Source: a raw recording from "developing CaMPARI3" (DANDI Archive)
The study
CaMPARI is a fluorescent calcium sensor that violet light converts permanently from green to red while calcium is high, marking active neurons. The authors expressed CaMPARI1 and candidate variants in mice with viral vectors and compared them by two-photon imaging of the living visual cortex.

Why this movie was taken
It is one of many recordings made to compare the sensors. Mouse AAV V15 D5 (P60) expresses variant 15 (CaMPARI3) after local AAV injection; imaged at 950 nm, 180 µm deep by the recording's name, during visual stimulation of unstored type and timing. The sensor dims reversibly when calcium rises. Left: fluorescence. Right: same area, fall below each pixel's 85th percentile in this clip, in noise units (black 1, white 17), so a calcium rise appears white. The clip runs 0 to 59.6 s in 150 frames, about 0.4 s apart, each averaging 12 raw frames, smoothed in time and space. It is a 124x124 px crop of a 512x512 field, enlarged 3-fold; scale unknown. Crop and excerpt were selected using the authors' traces, so not a random sample. Motion and bleaching are uncorrected; mottle is noise, and movement, stray light or vessel shadows can also show.

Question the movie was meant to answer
Does the sensor's fluorescence change during the recording, and if so where, when and for how long?

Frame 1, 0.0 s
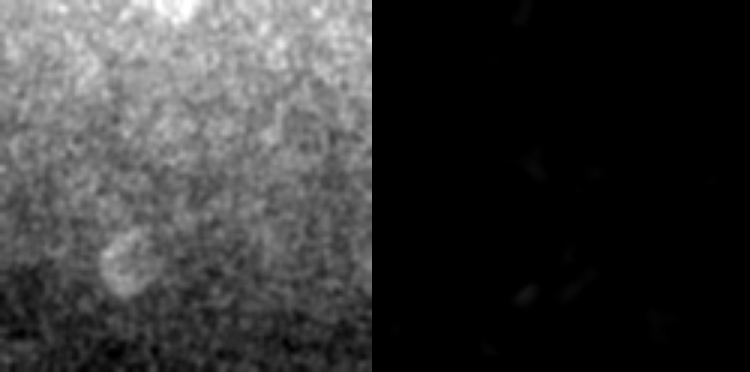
The cells here are neurons in the visual cortex of a living mouse, about 180 µm down, a depth that usually falls in layer 2/3. Local AAV injection has made them produce CaMPARI3, a fluorescent protein coupled to calmodulin and a calmodulin-binding peptide. When a neuron fires, calcium enters through voltage-gated channels and binds calmodulin, and the sensor dims; as pumps and exchangers clear calcium, it brightens again. Violet light would make the change permanent, but the recording probes only the reversible dimming, which should report spiking as the animal receives visual stimuli.

One rounded cell body stands out, its rim slightly brighter than its middle, as expected if the sensor is mostly kept out of the nucleus. The grainy haze around it is probably neuropil, the mesh of labelled dendrites and axons. It fades steeply across the field, which could reflect uneven expression or a vessel shadow rather than activity.

The neurons are probably not far from resting calcium: the soma is clearly fluorescent and the map of fluorescence loss is almost black. The map starts from each pixel's 85th percentile, however, so a small loss from a still brighter state would not show, and slow bleaching could later imitate a weak, widespread calcium rise. The few faint patches, including some near the soma, are close to noise level and do not yet indicate firing.

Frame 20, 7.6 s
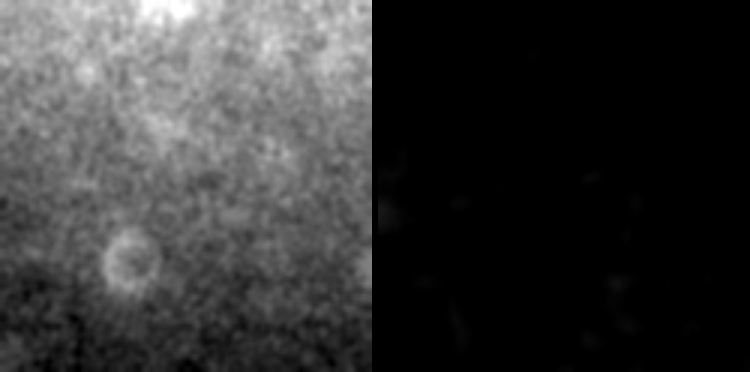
The labelled neuron shows no deep, lasting fall in fluorescence during these 7.6 s, so nothing suggests the sustained calcium entry that a long burst of spikes would bring. A few isolated spikes could still be hidden in the noise. With stimulus timing unknown, the cell may have had no stimulus yet, or one it does not prefer.

The soma does brighten: between 1.2 and 4.8 s it comes to stand out about a third more from its surroundings, then loses over half of that gain by 7.2 s. Calcium leaving the cell and returning could do this, but two other bright structures at the field's edges also gain contrast over the same early seconds, which favours a small change of focus. The map of fluorescence loss stays black throughout because it begins only below each pixel's 85th percentile, so it cannot show small losses while the cell is this bright.

The faint patches seen near the soma at the start disappeared within about two seconds, and those present now lie elsewhere and are just as weak, which fits noise better than active dendrites. The soma has become a clear bright ring around a darker centre, supporting the idea that CaMPARI3 fills the cytoplasm and is largely kept out of the nucleus.

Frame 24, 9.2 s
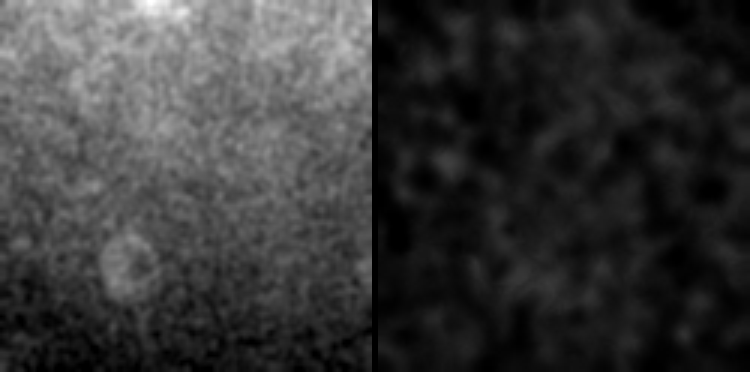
The labelled neuron and the neuropil start to lose fluorescence together, the first coordinated change in the recording. From 8.0 s the whole field dims, reaching about 8% below its earlier level by 9.2 s, while the soma falls by about 15%. The soma's contrast with its surroundings is therefore already down by more than a third, although the map of fluorescence loss, which starts only below the cell's brightest levels, does not yet set it apart from the mottled neuropil. Slow bleaching cannot explain an onset this quick.

One reading is that calcium is rising together in this cell and in many axons and dendrites, probably because visual input is driving the local network; CaMPARI3 in each would then bind calcium and dim.

The field-wide part is less certain, because even the darkest tissue dims by a similar fraction. A shared optical cause could do this: dilating vessels can lower the two-photon signal of neurons beneath them without any change in calcium (PMC12119086). Movement is another alternative for the soma, which shifts slightly and changes its ring shape as the dimming begins, so a focus change could contribute.

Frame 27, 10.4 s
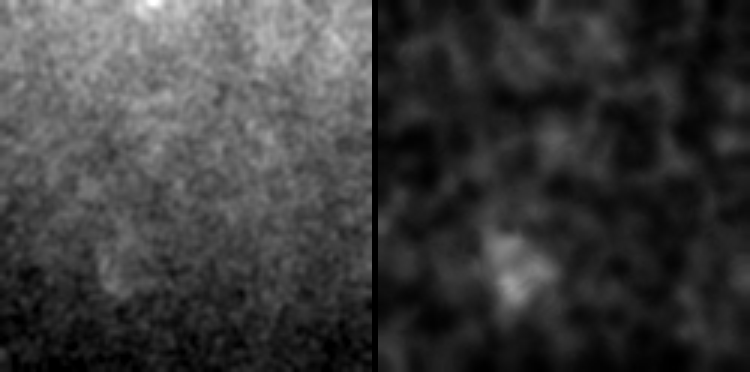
The labelled neuron now loses fluorescence much more strongly than the neuropil, as expected if it is firing and calcium is entering faster than it is cleared. Its contrast with the surroundings, falling since about 8 s, is down by some 60% at 10.4 s; in the map of fluorescence loss the soma emerges at 9.6 s, is distinct by 10.0 s and reaches about ten noise units by 10.4 s. A build-up over more than two seconds would fit calcium from successive spikes adding up, with CaMPARI3's binding kinetics and the temporal smoothing slowing the rise.

One side of the rim stays visible as a crescent while the rest nearly vanishes. That side is also where the resting ring is brightest, and the loss follows the resting distribution of sensor far better than a sideways displacement of the cell would, which favours dimming of the whole cytoplasm. A change of focus remains possible, since the bright structures at the field's edges fade in the same interval. The neuropil is only about 10% below its earlier level, so any network activation there is modest.

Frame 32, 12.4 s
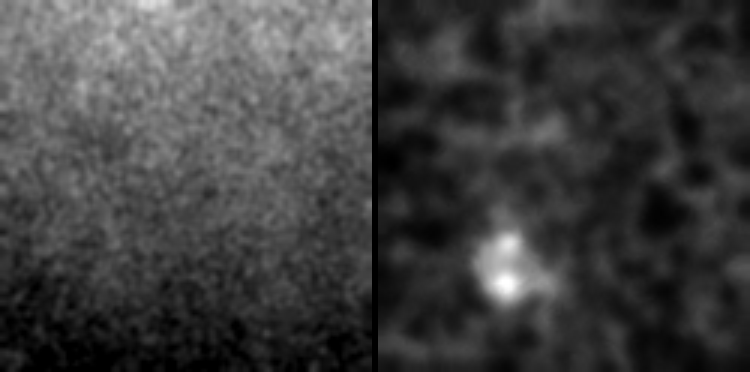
The labelled neuron's calcium probably keeps rising, as if spikes continue to arrive faster than pumps and exchangers can clear calcium. Its fluorescence loss grows steadily over these two seconds, to the top of the map's range in places. The crescent of rim still visible at 10.8 s fades by about 11.6 s, and the soma keeps only about a fifth of its earlier contrast with the neuropil haze. Loss is strongest at two opposite ends of the soma, perhaps where sensor-filled cytoplasm is thickest around the nucleus.

The fading ring scales down without spreading or sliding sideways, which fits dimming of the sensor in the cytoplasm. However, a cell slipping out of focus could also vanish, and the bright structures at the field's edges lose half or more of their contrast too, so the change is not confined to this cell: either neighbouring labelled cells or processes are active with it, or the tissue moved in depth. A faint streak leading from the soma, clearest at 11.2 s, could be a dendrite sharing the calcium rise, but only a stub remains. The neuropil deepens only slightly, to about 11% below its first level.

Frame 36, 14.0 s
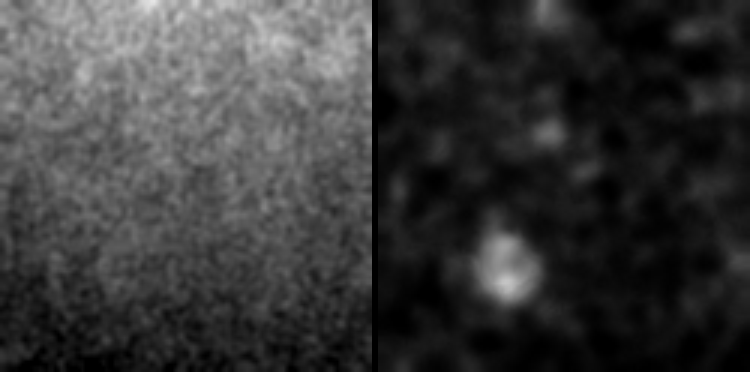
The labelled neuron has probably passed its calcium peak and is starting to clear calcium. Its fluorescence loss is greatest at about 12.8 s, holds until about 13.2 s, then falls by about a fifth by 14.0 s. This would fit firing that has slowed or stopped, with pumps and exchangers lowering calcium and CaMPARI3 slowly releasing what it bound. The soma is only beginning to brighten, as a faint, incomplete outline.

The neuropil recovers a little sooner: by 14.0 s it has regained roughly 30% of its fall, about twice the share regained by the soma, though it is still dimmed across the field. Axons and dendrites may have cleared a smaller calcium load, or the field-wide dimming may have a separate cause.

Loss now spreads more evenly through the soma, in place, favouring cytoplasmic calcium. Focus drift remains possible, because the bright structure at the field's edge is also still dimmed. A short stub from the soma, probably a proximal dendrite, remains dimmed, as does a spot in the neuropil. That spot coincides with a bright patch of the resting neuropil, so it is probably another labelled structure dimming together with this neuron.

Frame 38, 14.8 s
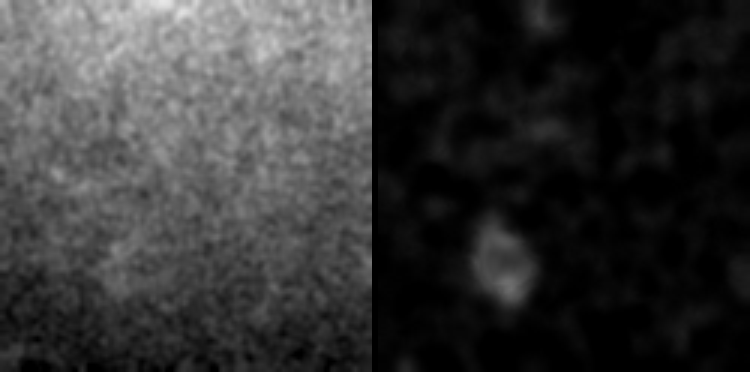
The labelled neuron is clearing its calcium: its fluorescence loss falls by about a third in 0.8 s, continuing the decline that began after 13.2 s. This suggests that firing has stopped or become sparse, so pumps and exchangers now outpace entry and CaMPARI3 releases calcium and brightens. Part of the soma's rim is reappearing where the cell was before, though it is still faint.

The remaining loss is strongest at one end of the soma and weakest just off its centre, where the resting ring is also palest. That matches sensor-filled cytoplasm around a sensor-poor nucleus, and favours cytoplasmic calcium. A cell returning to focus could leave a similar pattern, and a slight shift of the tissue at 14.8 s keeps movement possible.

The stub, probably a proximal dendrite, fades less than the soma. The neuropil has regained about half of its fall, its spot is nearly gone, and the structure at the field's edge is recovering too.

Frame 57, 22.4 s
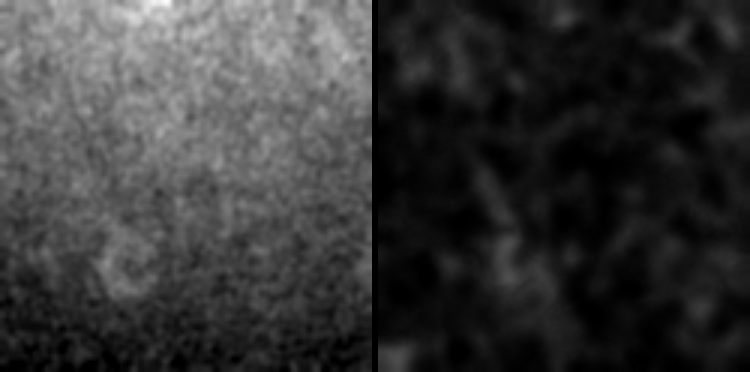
The labelled neuron finishes clearing its calcium, so CaMPARI3 returns toward its bright state. The somatic loss is a faint ring by 16.0 s, a trace on one side by 17.2 s and almost absent at 18.4 s, when the bright ring stands again where it was before. The whole response lasted about 10 s from the first dimming at 8 s, with a fall only slightly slower than its rise. The soma regains about 70% of its best earlier contrast and the neuropil nearly all of its brightness, so bleaching cannot be the main cause, though some bleaching or a lasting focus change may explain the shortfall. A temporary focus shift is not excluded.

A second, weaker episode then begins. Mottled loss returns across the neuropil from about 20 s, and the soma dims with it, losing about a fifth of its contrast by 22.4 s. A streak leading to the soma dims too; it is probably a dendrite, since a faint process lies there at 20.0 s, so calcium may be rising in it. But the ring remains clearly visible, and sideways displacement explains the uneven loss about as well as dimming; strong firing is not shown.

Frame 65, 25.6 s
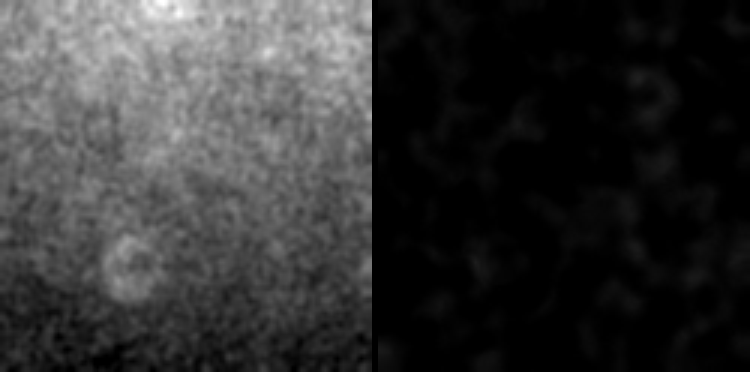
The second episode ends without the labelled neuron firing strongly. Its loss of fluorescence peaks at about 22.8 s at some six noise units, along one side of the soma and nearby, when its contrast is down by about a quarter, then fades to almost nothing by 25.6 s. The bright ring stays visible throughout, so any calcium rise was small, perhaps a few spikes or input that stayed mostly below threshold. The dendrite-like streak is already breaking up at 22.8 s and is lost by 23.6 s; such a brief, faint signal cannot establish dendritic calcium entry.

The neuropil stays patchily dimmed until 24.4 s and then brightens across the field within about 1.2 s. A shared cause is likely: many axons and dendrites falling quiet together, blood vessels returning to their resting width, or the tissue settling after a movement. Field-wide dimming has now occurred without the soma vanishing, which modestly favours real firing in the first response, although this field-wide dimming was only about half as deep.

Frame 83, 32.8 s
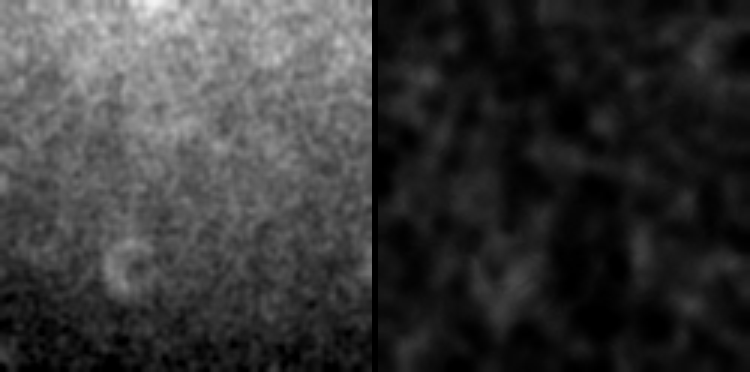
The neuropil stays near its bright level for about six seconds, then loses fluorescence across the field for a third time. The map holds only scattered flickers until 30.4 s, faint patches at 31.6 s and widespread mottling at 32.8 s. Field-wide dimming has now begun near 8, 20 and 32 s, roughly every 12 s. Such spacing would suit repeated visual stimuli driving many axons and dendrites together, though three onsets with unknown stimulus timing cannot prove it, and a recurring body movement, vessel dilation or a light artefact could do the same.

The labelled neuron remains bright through the quiet period, so it shows no sustained firing between episodes. It starts to dim together with the neuropil, and at 32.8 s has lost about six noise units in a V along the lower part and one side of the soma, against about four in the neuropil. This could be the start of calcium entry, but the soma changed shape at 31.6 s and the loss does not follow the resting ring, so movement is equally plausible. Whether the whole ring now fades will help decide.

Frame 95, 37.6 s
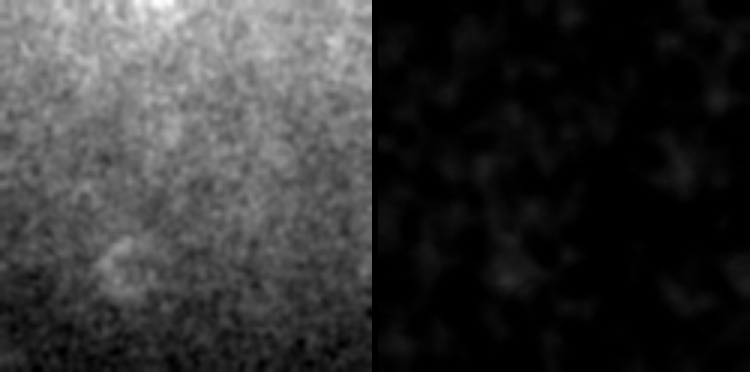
The labelled neuron gives another weak response, perhaps a modest calcium entry, about as strong as the one near 23 s. Its loss grows to some six noise units by 34.4 s, when its contrast is down by about a third and only the lower rim remains distinct. The ring is re-forming by 36.0 s, but by 37.6 s the soma has regained only about half of the contrast it lost. If this is calcium, there were probably fewer spikes than in the first response, so less to clear. At its peak the loss broadly follows the resting ring of sensor, as cytoplasmic calcium would; from about 35 s it becomes uneven in a way that displacement explains nearly as well, so movement probably contributes then.

The neuropil stays mottled until 36.8 s, then brightens almost everywhere by 37.6 s. The field-wide episodes so far last about 5 to 7 s, which suits a repeated driver such as the stimulus. Yet so abrupt an end, much faster than the soma's first recovery, could also reflect changing stray light. An oblique streak away from the soma lasts from 35.2 to 36.8 s, perhaps one active process.

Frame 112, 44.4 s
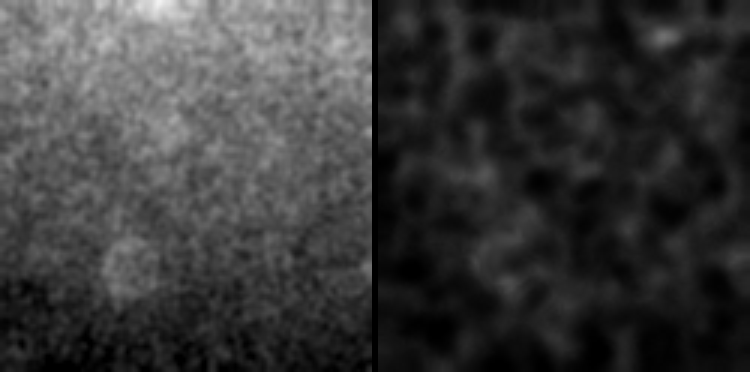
The neuropil rests for about three seconds, then dims across the field a fourth time, and the labelled neuron dims with it, weakly. The map of fluorescence loss is almost black at 40.8 s, mottled everywhere by 42.0 s, weaker at 43.2 s and stronger again at 44.4 s, as if two field-wide dimmings follow closely. The onsets are now about 12, 12 and 10 s apart, so a fixed-interval stimulus fits less well, and network state, body movement, vessel dilation or changing light gain weight.

The soma keeps its bright outline but falls by about 7% at 42.4 s, nearly twice as much as the tissue around it, so its contrast drops by about a quarter before partly returning by 44.0 s. That could be a few spikes, yet the loss is uneven and too small to separate calcium from slight movement. The cell's first large response therefore does not simply accompany every field-wide dimming. At 44.4 s the soma dims again and looks rounder, with a more evenly filled centre, which could be noise or a small focus shift. A faint streak beyond the soma at 43.2 s may be an active process, but its shape does not hold.

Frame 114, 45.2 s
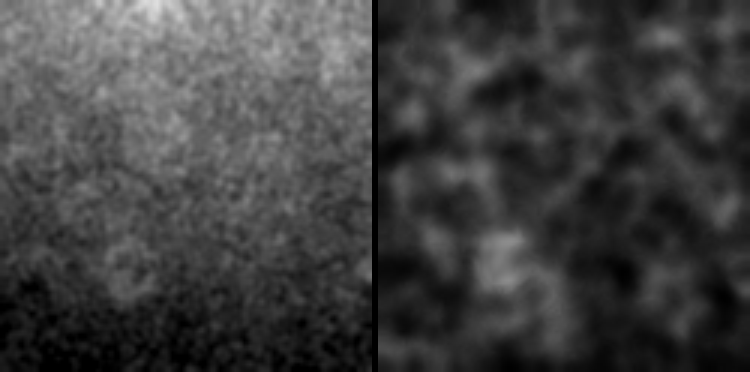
The labelled neuron now dims well beyond the neuropil, so calcium is probably entering and a second large somatic response may be starting. A faint C along one side of the soma at 44.4 s strengthens within 0.8 s into a broad patch of about ten noise units, well above the weak responses near 23 and 34 s but below the first. The soma and the neuropil begin this fall together at about 44 s, the soma simply falling further, so nothing here shows network input building up before the cell fires.

The loss looks lopsided, covering one side and part of the centre, while a thinner ring remains visible slightly displaced. Overall, though, it follows the resting distribution of sensor much better than a sideways shift of the cell would, which favours cytoplasmic calcium; a focus change could still contribute. The neuropil's loss deepens too, in patches beside the soma and across the field, suggesting a shared driver, neural, vascular or mechanical. A dim band trailing from the soma could be a dendrite, but is too faint to assign.

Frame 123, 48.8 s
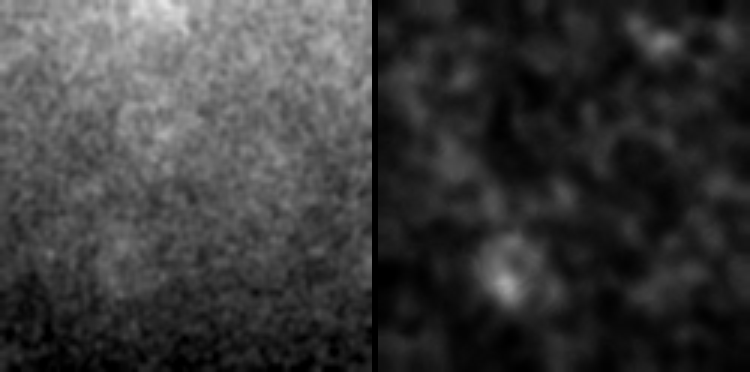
The labelled neuron holds its second large response, probably a substantial calcium entry, though smaller than the first. Its fluorescence loss reaches about ten noise units by 45.6 s and stays there through 48.0 s, while the bright ring fades to a faint smudge with less than half the contrast it had at 40.8 s. A plateau this long suggests spikes continue to arrive about as fast as calcium is cleared.

The loss is lopsided at first, but by 48.8 s it forms a fairly complete ring around a weaker spot near the centre, strongest at one end. That matches sensor-filled cytoplasm around the nucleus and favours calcium, although the blurred soma keeps a focus change possible.

A streak joining the soma sharpens from 45.2 to 46.4 s, then breaks up by about 47.2 s, with parts still dimmed. It is probably a dendrite sharing the calcium rise. By 48.8 s the neuropil has regained about a third of its fall, while the soma remains just as dim relative to its surroundings, so the neuropil again recovers first. This argues against stray light as the sole cause.

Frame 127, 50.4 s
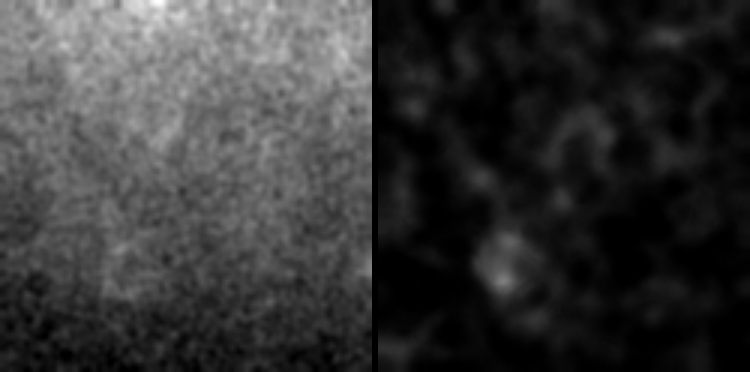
The labelled neuron's calcium probably stays raised while the tissue around it recovers. Its fluorescence loss in the map falls by perhaps a quarter in 1.6 s, but the surrounding tissue brightens by the same amount, so the soma's contrast stays at about half its level before the response. Sparse continuing spikes could hold it there, as could slow release from CaMPARI3 or incomplete return to focus. A bright structure at the field's edge, which had dimmed with the soma, is nearly back by 50 s, which argues against a shift of focus affecting the whole field.

At 49.2 to 49.6 s the loss forms its clearest ring around a weak centre, strongest at two opposite ends as in the first response. This favours cytoplasmic calcium around a sensor-poor nucleus. By 50.4 s one side has recovered ahead of the other and a partial bright rim is back, so slight movement may contribute.

The neuropil has now regained about two-thirds of its fall, yet a beaded streak leading toward the soma stays faintly dimmed until about 50.0 s, then shrinks mainly to one spot. It is probably the dendrite suspected earlier, still clearing its calcium.

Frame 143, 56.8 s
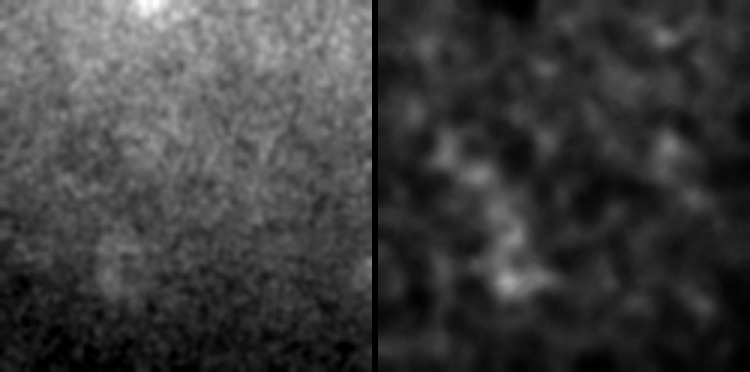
The labelled neuron recovers from its second large response, dims briefly, recovers again, and then starts to dim once more. The soma stays dim until about 51.2 s, then regains most of its contrast by 52.8 s, about 8 s after the response began. From 53.2 s the whole field dims by about 3% for less than two seconds, and the soma loses some six noise units at 54.0 s, as much as in the weak responses near 23 and 34 s; the uneven loss fits displacement better than dimming of the ring. At 55.6 s the bright ring stands whole in its former place, so the sensor recovers reversibly.

From 56.0 s the neuropil dims again, only about 3 s after the last onset, which weakens a fixed rhythm further. The soma dims with it and by 56.8 s has lost about nine noise units and a third of its contrast, so calcium is probably rising. A streak of loss now runs into the soma, through the spot where the beaded streak lingered at 50.4 s. That recurrence supports a real process, probably a dendrite, though movement of one fixed structure could also repeat it. The somatic loss covers mainly one side and the lower rim, leaving a narrowed outline, so displacement may contribute and firing is unproven.

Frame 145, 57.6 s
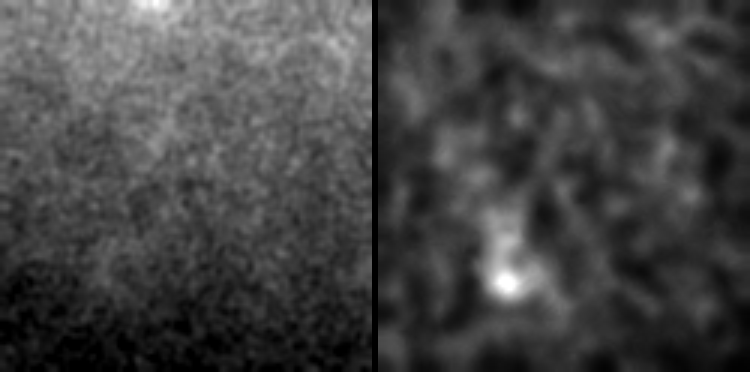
The labelled neuron is now probably in its third large response, with calcium entering its soma fast enough to make firing more likely than at 56.8 s. Its fluorescence loss climbs steadily over 0.8 s, reaching the top of the map's range at one end of the soma, while the bright outline fades to a faint smudge with about 40% of its contrast left. The neuropil, already dimmed by 56.8 s, changes much less, so the soma again outpaces a weaker field-wide dimming.

The loss forms a J around a weaker spot beside the centre, which partly matches sensor-filled cytoplasm around the nucleus and fits a sideways shift of the cell poorly. It is concentrated at the lower end, one of the two ends that dimmed most before; thicker cytoplasm there could contribute, but so could a focus change.

The loss next to and within the soma strengthens while the outer part of the suspected dendrite stays dimmed at about the same level, little above the deepening neuropil. A calcium rise along the process is possible, but only its end at the soma clearly shares the growing response.

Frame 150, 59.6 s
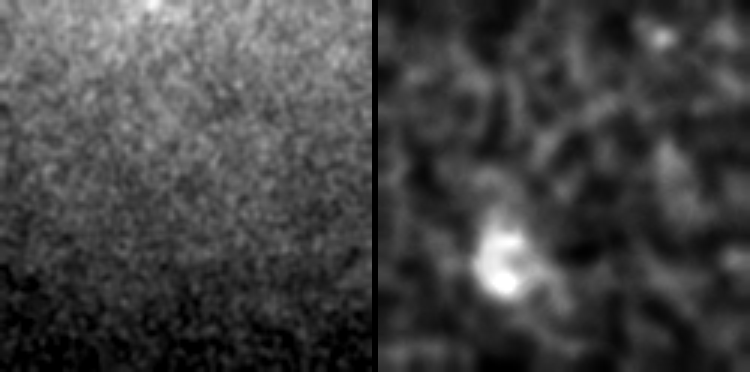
The labelled neuron probably continues its third large response, with calcium entering faster than it is cleared and then holding high. Its fluorescence loss, concentrated at the lower end at 57.6 s, spreads up one side by 58.4 s into a thick C around a weaker spot beside the centre. It then stays near the top of the map's range, rivalling the first response, while the bright outline disappears into the haze, with about 15% of its contrast left.

The spread to both ends matches the cell's resting ring and not a sideways displacement, and fits calcium in cytoplasm around a sensor-poor nucleus. A focus shift remains possible, because bright structures at the field's edges also lose contrast. A short stub beside the lower soma also stays dimmed, probably a proximal process sharing the rise.

The neuropil has fallen by about 8% since 55 s, nearly as deep as in the first response, so the soma's much larger loss again sits on a field-wide dimming. The clip ends before recovery, leaving this response's duration, and the test of whether the ring returns in place, unknown.

